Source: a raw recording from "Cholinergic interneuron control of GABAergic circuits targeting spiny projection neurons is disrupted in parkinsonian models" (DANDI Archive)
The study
Cholinergic interneurons release acetylcholine in the striatum, where it acts on GABAergic interneurons that regulate spiny projection neurons. The authors compare this circuit in healthy mice and mouse models of Parkinson's disease.

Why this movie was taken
It is one of many repeated trials made to measure electrically evoked acetylcholine release in control and Parkinson's-model slices; it was not chosen for what it shows. This is a Parkinson's-model mouse (male C57BL/6; keywords include dopamine depletion), mouse 2, slice 3, field 1, trial 2. A live 280 µm sagittal slice was imaged by two-photon (920 nm) with GRAB-ACh3.0, a membrane sensor that brightens on binding extracellular acetylcholine. Left: fluorescence, fixed contrast. Right: dF/F against the 3 s before the pulse, black -20%, white +150%. The scanned disc is 50 µm across (0.13 µm raw pixels, enlarged 3x); corners and central dot are unscanned. 240 frames, 0 to 12.28 s, about 51 ms apart. One electrical pulse, from a bipolar electrode outside the field, is logged at 4.95 s. Frames are smoothed in space and over three time points, blurring fast onsets; fine flicker is photon noise; motion and bleaching are uncorrected. No clock is described.

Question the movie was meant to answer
Does sensor fluorescence change around the pulse in this field, and if so when, where, how much and for how long?

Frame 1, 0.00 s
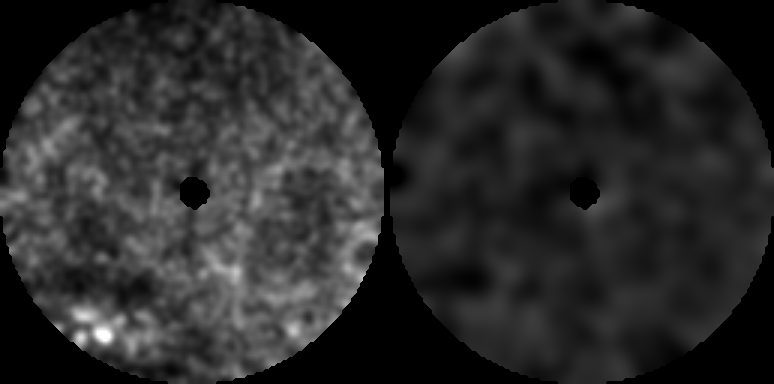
Striatal neuropil fills this field, a dense weave of axons, dendrites and glial processes with GRAB-ACh3.0 on the membranes of expressing cells. The sensor, built from a muscarinic receptor scaffold, brightens when extracellular acetylcholine binds it. In striatum, most acetylcholine comes from sparse cholinergic interneurons, whose branching axons cover large territories. These cells often fire spontaneously even in slices, while acetylcholinesterase quickly breaks down what they release. Released acetylcholine reaches nicotinic receptors on GABAergic interneurons and muscarinic receptors on many cells and terminals, thereby shaping spiny projection neuron output. Dopamine normally restrains cholinergic interneurons through D2 receptors, so dopamine depletion could alter release, which this trial helps measure. A pulse near 5 s should excite local axons directly.

For now the tissue is unstimulated. Sensor fluorescence is widespread and finely granular, as expected of labelled neuropil, and a dimmer rounded area about 10 µm across, beside the centre, is probably an unlabelled cell body. The very bright spots near one edge could be strongly expressing membrane or autofluorescent material. dF/F sits near zero with weak mottling that photon noise can explain, so no release event stands out. Because dF/F is relative, it cannot reveal the absolute level of ambient acetylcholine.

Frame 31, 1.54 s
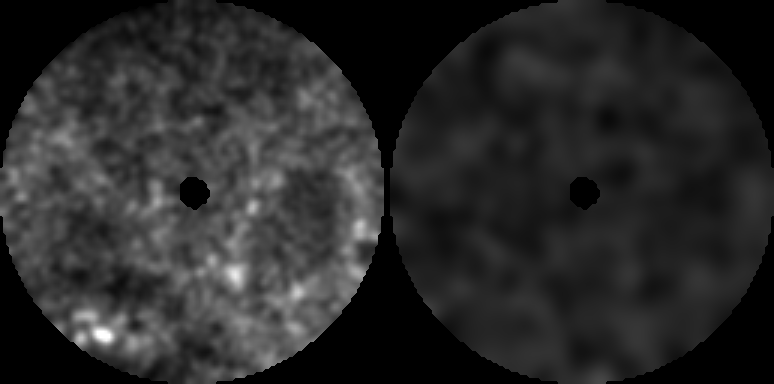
The unstimulated neuropil holds a nearly steady level of sensor fluorescence, so whatever acetylcholine is present is probably being released and broken down at about the same rate. Across the field dF/F sits only 2-4% above its later reference, easing slightly, and its faint patches move from one sampled moment to the next without growing or spreading, as photon noise would. The slow sag is probably bleaching, since other slices in this study, control included, sag in the same way before the pulse; a matching small fall in ambient acetylcholine cannot be excluded.

No spontaneous release event stands out. Cholinergic interneurons could still be firing here: scattered, unsynchronised release that acetylcholinesterase clears quickly could stay below this noise, or the local axons could simply be quiet. The movie cannot separate these. The dim, probably unlabelled cell body and the bright spots keep their places, so the same tissue stays in focus and gives a stable starting point for the pulse.

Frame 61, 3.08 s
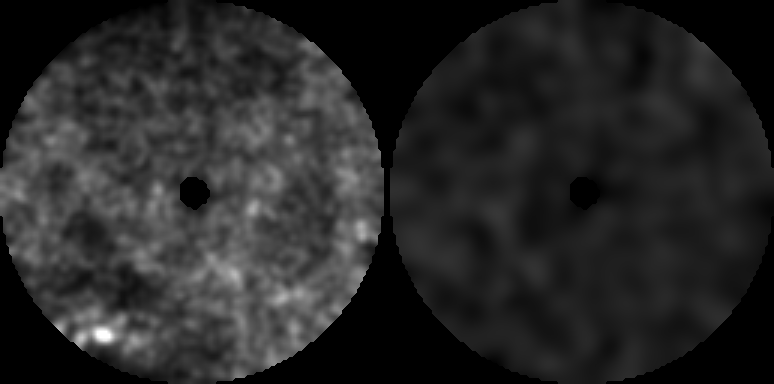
The neuropil remains at its unstimulated level, with no burst of acetylcholine release detectable above the noise. Weak dF/F patches appear in different places at successive moments and do not last, grow or spread, unlike a release event that fills a patch of extracellular space and then clears. In other slice work, cholinergic interneurons often fire a few times per second, so their axons could have released acetylcholine several times in this interval. If they did, the release was too small, too scattered or too quickly hydrolysed to show here; the frames do not tell us whether they were firing.

The tissue is now inside the 3 s reference period, so an average near zero is partly built in, although a sizeable brief transient would still stand out. The dim, probable cell body is less sharply outlined than before, which noise or a slight focus shift could explain, while the brightest spot stays in place.

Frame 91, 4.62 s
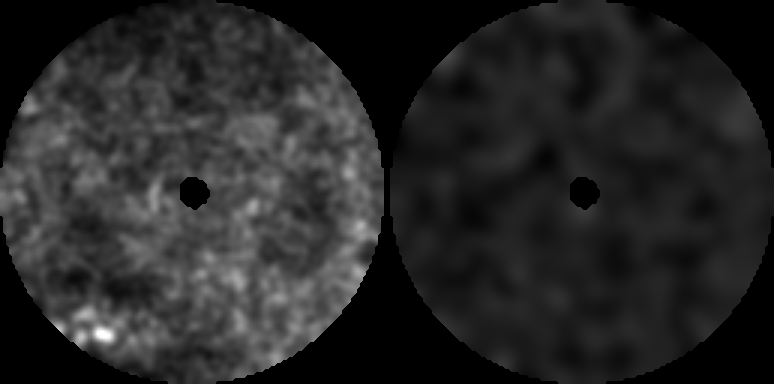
The neuropil has not visibly changed and is still at its unstimulated level about 0.3 s before the logged pulse. dF/F stays near zero across the field; its weak light and dark patches, including a small one at 4.11 s, are gone by the next sampled moment, so they look like photon noise rather than acetylcholine spreading and being cleared. The sampled moments are about a quarter of a second apart, so a shorter spontaneous transient between them could be missed.

The lack of a slow rise or fall suggests that ambient acetylcholine, sensor brightness and focus are all fairly steady as the pulse approaches. The brightest spot holds its place, and the dim, probable cell body remains only loosely outlined. A sustained, field-wide brightening soon after 4.95 s would therefore be hard to attribute to drift, and would point to acetylcholine released by the stimulated axons.

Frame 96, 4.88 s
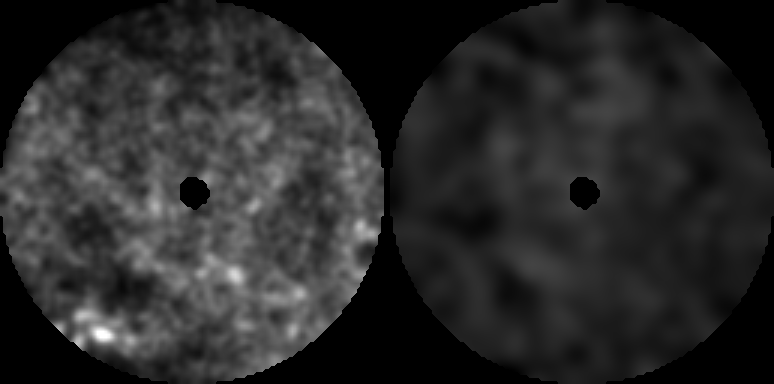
The neuropil is still essentially at its unstimulated level until the last moment of this interval, when dF/F lifts faintly across the middle of the field and the tissue beside it. From 4.62 to 4.83 s the weak patches keep rearranging without growing, as photon noise does. At 4.88 s the inner tissue is up by about 10%, while the outer third of the disc has not moved.

This moment is labelled about 70 ms before the logged pulse, so the lift should not be read as acetylcholine released ahead of stimulation. Averaging over three time points mixes in a quarter of the next scan, during which the pulse is logged. An inner-first lift at this same time appears in other slices of this study, control and Parkinson's-model alike, which makes noise or spontaneous release an unlikely cause. The simplest reading is that each scan reaches the inner tissue last, after the pulse has fired, so the start of evoked release shows there first. It does not mean that axons in the middle of the field released earlier.

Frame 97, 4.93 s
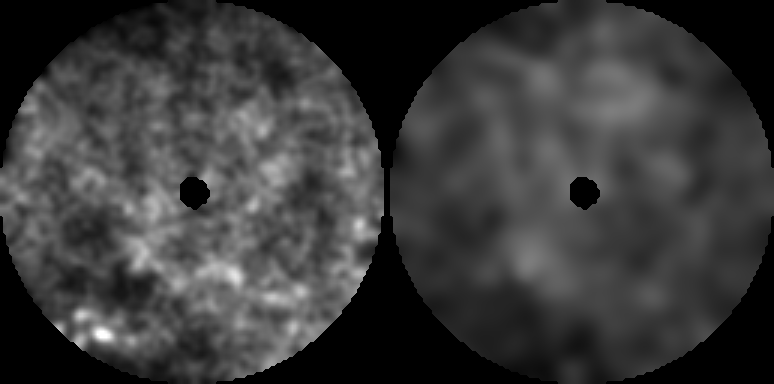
Cholinergic axons have begun releasing acetylcholine in response to the pulse: GRAB-ACh3.0 now brightens across most of the neuropil. The faint lift at 4.88 s has strengthened and spread as release predicts, so noise is not a sufficient explanation. dF/F is now roughly 20-30% over much of the field and nearer 50% in patches several micrometres wide, while raw fluorescence rises by about a fifth to a quarter. This moment is labelled just before the logged pulse, but the scan lasts about 50 ms and the pulse is logged within it, and time averaging also carries signal back from the next scan.

The rise is uneven: about 33% in the inner tissue but only about 13% near the rim, and weakest beside the bright spots. Other slices of this study show the same inner-to-outer gradient at this moment, so most of it probably reflects the order of scanning within the pulse's frame rather than release spreading outward. Smaller patches on top of it could reflect axon density, sensor expression or noise. No single source or true travelling front can be claimed; many release sites activated together remain the best reading.

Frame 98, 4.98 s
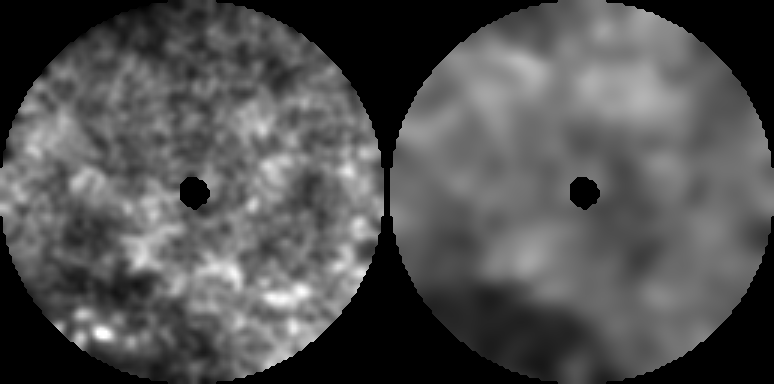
Stimulated cholinergic axons have now released acetylcholine throughout most of this neuropil, confirming that the earlier lift was the start of an evoked response. About 30 ms after the logged pulse, dF/F has roughly doubled to about 50% over much of the field and reaches 80-100% in patches, several of them where the rise was already strong. This averaged image still includes part of the scan interrupted by the pulse, so the underlying response is probably higher, near 60% and already about maximal. The near-simultaneous rise fits many release sites firing together.

One zone, about 20 by 12 µm and containing the brightest spot, stays near zero, with a fairly abrupt border. At rest it is as bright as the neuropil around it, so it is not simply an empty or unlabelled gap; much of its light must come from something that does not respond, such as autofluorescent material or sensor that acetylcholine cannot reach. Locally absent release is also possible: in other tissue, acetylcholine spreads only about 1 µm from release sites (reviewed in PMC8878708), too short to fill such a zone from its edges. The brightest spot itself does not respond, which favours autofluorescence, though its core is saturated in the fluorescence panel.

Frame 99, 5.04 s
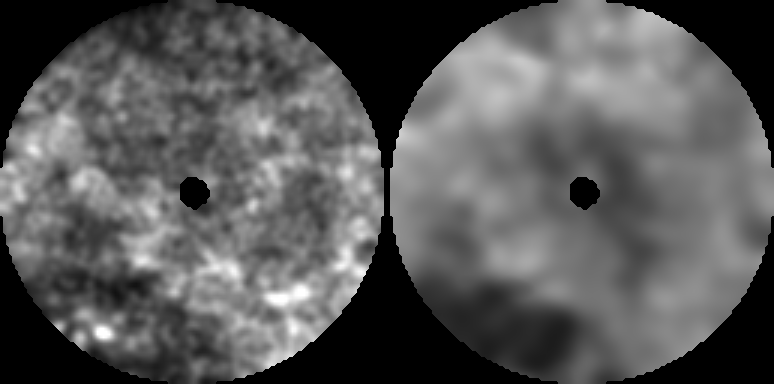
Acetylcholine signal stands at its highest displayed level through most of the neuropil about 90 ms after the pulse. Typical dF/F is now about 60%, modestly above the previous image. The clearest gain is along one margin of the field, where separate strong patches have merged into a broader area near 90-100%. Averaging over three time points would turn an abrupt rise into just such a two-step climb, so sensor activation was probably near its maximum by the previous scan. Continuing release or slow diffusion is not needed.

Tissue around the centre has instead stayed level or slipped, to about 35-40%. That difference in timing is also seen in other slices of this study, because the centre is scanned last and caught the response first; it is not evidence of earlier hydrolysis there. Its lower amplitude is more telling, since the centre responds nearly as strongly as its surroundings in most of those slices. Fewer release sites or more non-responsive background could cause it. The dim, probable cell body brightens by nearly the same fraction as the neuropil around it, as expected if most of its light comes from neuropil above and below. The unresponsive zone remains near zero with its border intact.

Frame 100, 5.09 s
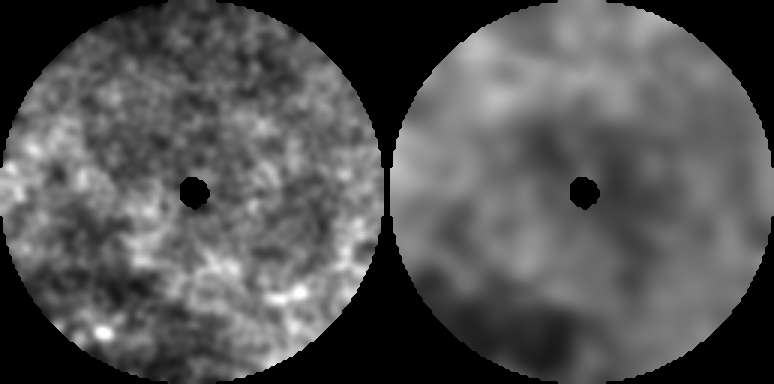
Acetylcholine clearance and sensor unbinding now outpace any further supply, so the evoked response has passed its peak about 140 ms after the pulse. Typical dF/F has slipped from about 60% to 50-55%, and the strong patches along the margin that gained last have dimmed and broken up, though a few still reach about 90% or more. Acetylcholine may already have been largely removed by diffusion and acetylcholinesterase. The fall also includes acetylcholine leaving GRAB-ACh3.0, blurred by time averaging, so it is not a direct measure of enzyme speed.

Tissue beside the centre is at about 30%, the lowest of the responding areas. Because the inner tissue is scanned late in each frame, it appears slightly ahead in its decay everywhere in this study, and that head start does not show faster clearance. The low amplitude is less easily explained this way; fewer release sites or more non-responsive background remain possible. The unresponsive zone stays near zero, with no sign of signal spreading in as its neighbours decline.

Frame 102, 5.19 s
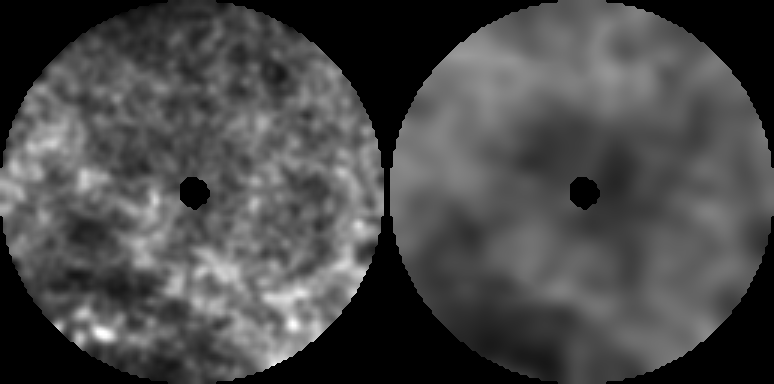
Acetylcholine signal is still leaving the neuropil, and no second release is visible about 240 ms after the pulse. Typical dF/F has slid from 50-55% to about 40% over two successive scans, and the strong patches have dropped from about 90% or more to about 60-65%. These patches lose the most in absolute terms, as expected if every region decays by a similar fraction, so the field is becoming more uniform without needing faster hydrolysis there. In other slices of this study the same sensor loses half its signal within about 0.15-0.26 s of the peak, so unbinding can be at least that fast; any slower decay would need another cause, such as lingering acetylcholine.

The tissue around the centre stays lowest, at about 20%, supporting a real local difference in amplitude. The unresponsive zone remains near zero; its border looks softer mainly because adjoining neuropil has dimmed, rather than because acetylcholine signal has clearly spread in.

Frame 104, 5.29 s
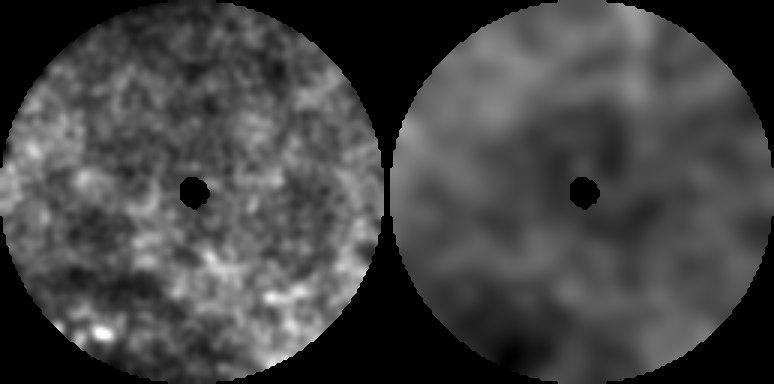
The evoked acetylcholine signal keeps fading about 340 ms after the pulse, with no sign of renewed field-wide release. Typical dF/F has eased from about 40% to about 33%, a little over half its peak about 250 ms earlier. Both sensor unbinding and lingering acetylcholine could set this pace. It is slower than in other slices of this study, where the same sensor has lost more than half by this delay, so unbinding alone may not be enough.

The decline is not uniform. The margin that gained most late in the rise also keeps the most, at about 50-60%, while the opposite margin is near 35% and the tissue around the centre is lowest among the responding areas, at about 20%. One narrow streak in the outer neuropil also remains near 60% or more, but its shape changes between scans, so noise probably contributes.

Part of the unresponsive zone at the rim dips below zero. Noise or a small tissue shift is likelier than acetylcholine falling below its resting level where no response was seen.

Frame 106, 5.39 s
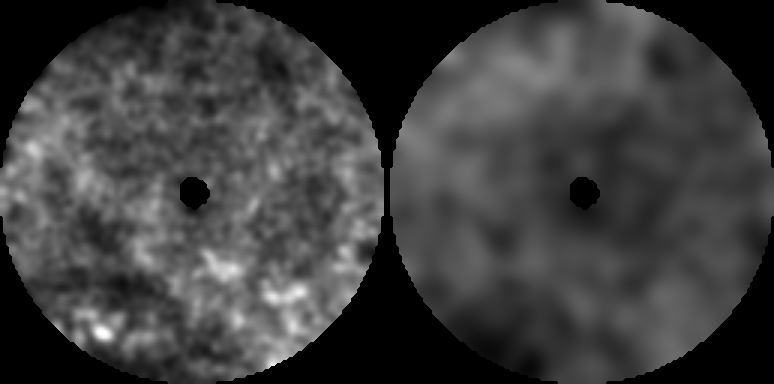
Sensor-bound acetylcholine continues to fall about 440 ms after the pulse, and typical dF/F has now dropped to about 27%, just under half its peak. The slowing loss per scan is expected of a roughly exponential decay, and no rebound points to renewed field-wide release.

The narrow streak in the outer neuropil has faded and broadened into its surroundings, so it was probably a mixture of residual signal and noise rather than a sustained release site along one axon. A spot a few micrometres wide beside it has dropped to near zero; it spans two scans, but these share averaged data, so noise remains likely.

The margin that gained most still holds about 45-50%, while tissue around the centre is near 15%. The regional difference outlasts individual patches and reaches over many micrometres, which noise should not do. A larger initial response explains part of it, but this margin has also kept a larger fraction of its peak than the centre, so slower local loss is becoming likely. The unresponsive zone stays near zero, and its below-zero dip has shrunk, favouring noise.

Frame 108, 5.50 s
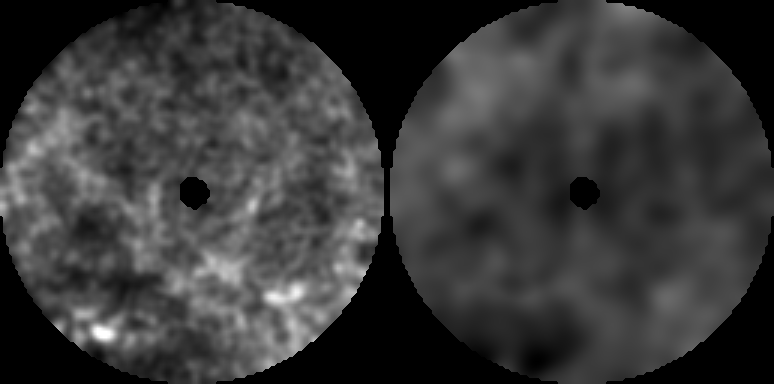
GRAB-ACh3.0 continues to lose its evoked signal about 550 ms after the pulse, with typical dF/F easing from about 27% to about 20%, roughly a third of its peak. The neuropil is still above its unstimulated level. Sensor unbinding explains part of this tail, but the same sensor is nearer baseline at this delay in most other slices of this study, so some lingering acetylcholine is likely.

The margin that had held 45-50% now declines too, to about 35-40%, and its broad plateau breaks into smaller patches. It remains well above the tissue around the centre, which is near 12%. A larger starting response contributes, but the margin still keeps a larger share of its own peak, so slower local clearance or prolonged weak release there remains a good candidate. Small spots near the centre approach zero, but they shift between scans and are probably noise on a shrinking signal.

The unresponsive zone dips slightly below zero again at the rim, where fluorescence is noisy; this is weak evidence for any fall in acetylcholine.

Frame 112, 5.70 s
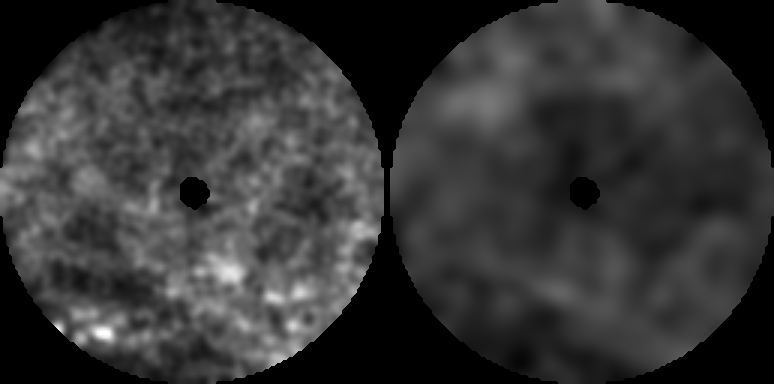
The neuropil around the centre is close to its unstimulated level about 750 ms after the pulse, while the outer tissue is still recovering. Typical dF/F has eased from about 20% to 16%, with about 5-7% around the centre.

The slowest recovery lies along the margin that gained most at the peak. It averages about 25-35%, with patches of 45-60%, and raw fluorescence there is still more than a third above its pre-pulse level. The patches shift between scans and include noise, but the raised background beneath them is broad and persists from scan to scan, so the region as a whole has kept its signal. Slower local clearance or weak ongoing release could sustain it. Different sensor behaviour on the cells there is another possibility; the tissue shifts sideways by less than 0.2 µm after the pulse, too little to explain a broad rise, although a change in focal depth is harder to exclude.

A faint streak beside the unresponsive zone persists over several scans near 30-35%. Some bright structures in that part of the tissue dim meanwhile, so a slight focus shift is as plausible as lingering acetylcholine.

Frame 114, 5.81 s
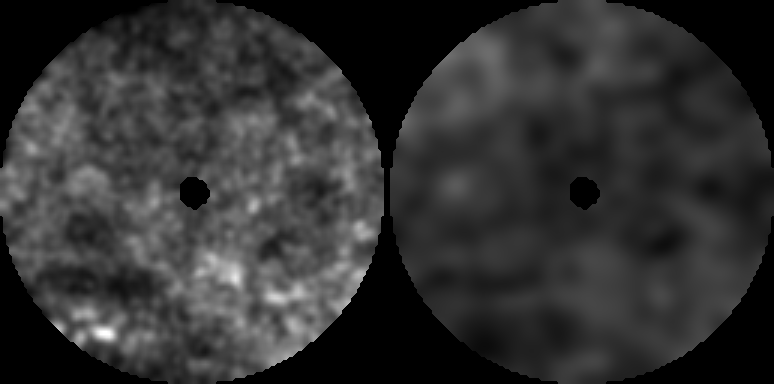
A modest evoked signal remains about 860 ms after the pulse: GRAB-ACh3.0 still averages about 12% dF/F, a fifth of its peak, down from about 16%. The tissue around the centre is near 6%, and with the surroundings this low the unresponsive zone hardly stands out. No new release is evident.

The margin that gained most is still the slowest to recover. It averages about 20-30%, and its brightest patches, at roughly 40-50%, now sit nearer the rim. The steady fading argues against strong sustained release there, while slower clearance, a little prolonged release or a larger initial response remain possible. The streak beside the unresponsive zone has also faded into its surroundings, so it was probably noise or a small focus shift rather than acetylcholine lingering along a structure.

A rounded structure a few micrometres across, elsewhere in the outer neuropil, now reaches about 35%. It is too isolated and brief to count as release; noise or focus could explain it.

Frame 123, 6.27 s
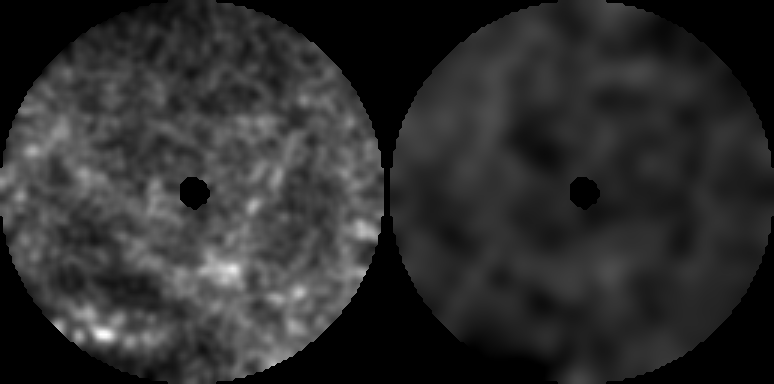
The neuropil is approaching its unstimulated level about 1.3 s after the pulse, with most dF/F now about 5-10%. No new field-wide release appears.

The clearest remaining signal lies along the margin that gained most and in the band beside it. Up to 6.17 s this tissue averages about 20-30% while the centre is within about 6% of zero; by 6.27 s it has fallen to about 10-20%. The difference is too broad and too steady across scans for photon noise, and raw fluorescence there is also still about a third above its pre-pulse level at 6.17 s. In this phase the field keeps about a quarter of its peak, in some places half, whereas other slices of this study, control and Parkinson's-model, keep 5-8%. The same sensor can therefore let go faster than this, so lingering acetylcholine, through slower clearance or prolonged release, is a reasonable explanation; local sensor differences or a change in focal depth remain possible. A spot near 40% at 5.96 s spreads and fades, and the earlier rounded structure has also faded, so neither is evidence of release.

Part of the unresponsive zone at the field edge drops to roughly -20%. Since that tissue barely responded to the pulse, movement or noise is likelier than acetylcholine falling below rest.

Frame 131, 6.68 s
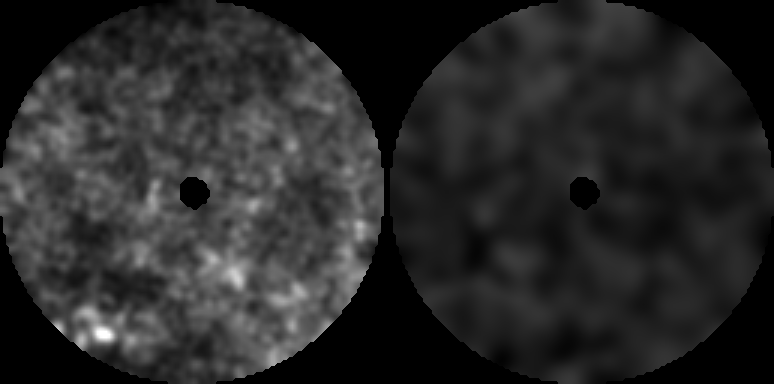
Most of the neuropil has returned close to its unstimulated level by 1.5-1.7 s after the pulse, as the evoked acetylcholine signal fades. Field-wide dF/F drops from about 7% to 2%, the tissue around the centre is at zero, and by about 6.5 s the picture is mostly small patches that change place between scans, much like the photon noise before the pulse.

The slow margin is not quite finished. Averaged over its whole width it is still near 10%, falling from 10-20% at 6.27 s, although its individual patches come and go. A small residue of acetylcholine there fits the slow decline already under way, though a slight change in focus could add to it. The dip at the rim of the unresponsive zone has become shallower by about 6.4 s but remains unsteady, favouring noise or movement over a lasting change. No second field-wide release appears; small spontaneous release from cholinergic axons could still be hidden in the noise.

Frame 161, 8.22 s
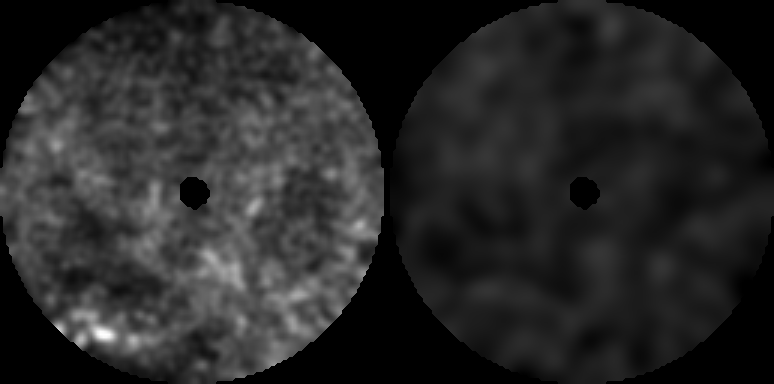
The last of the evoked signal fades between about 1.7 and 2.5 s after the pulse, and no second field-wide release follows. Most dF/F lies within about 10% of zero. The margin that recovered slowest still averages about 5-10% from about 6.8 to 7.4 s while the centre is at zero, then falls to about 2-3%. Patches of 20-30% within it at 6.94 and 7.19 s change place and are mostly noise, but they ride on this raised average. The field as a whole lifts by a few percent around 6.9 s before settling, too little to call a new release. The residue could be acetylcholine cleared slowly there, or a small slow change in focus.

The field ends the interval about 1% below its reference, in line with the slow loss seen before the pulse. A pause in cholinergic firing could lower ambient acetylcholine, but a brief or small fall would be hidden here, or missed between these sampled moments. The probable cell body and bright spot keep their places, so recovery is unlikely to be an artefact of losing focus.

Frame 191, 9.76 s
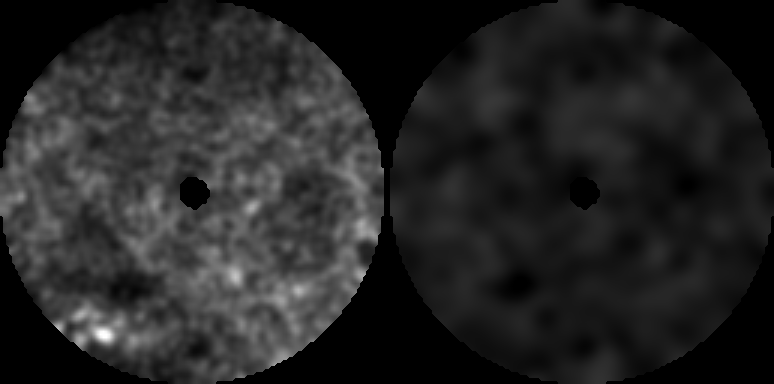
The neuropil stays at about its unstimulated level from 3.3 to 4.8 s after the pulse, with no second field-wide release of acetylcholine. Most dF/F is within about 10% of zero, and the weak light and dark patches rearrange from one sampled moment to the next, as they did before stimulation. A small dip to about -15% at 9.76 s, beside the unresponsive zone, is new and isolated, so noise is likelier than a local fall in acetylcholine.

The field average has settled 2-3% below its pre-pulse reference. That fits slow bleaching, because the same gentle decline was under way before the pulse and occurs in other slices of this study, control included; it is far too slow to have produced the evoked decay. A very small fall in ambient acetylcholine cannot be excluded, but a large lasting change can. Ongoing firing by cholinergic interneurons remains possible, because small, scattered releases cleared by acetylcholinesterase could stay below this noise or fall between sampled moments. The brightest spot and the probable cell body remain in place.

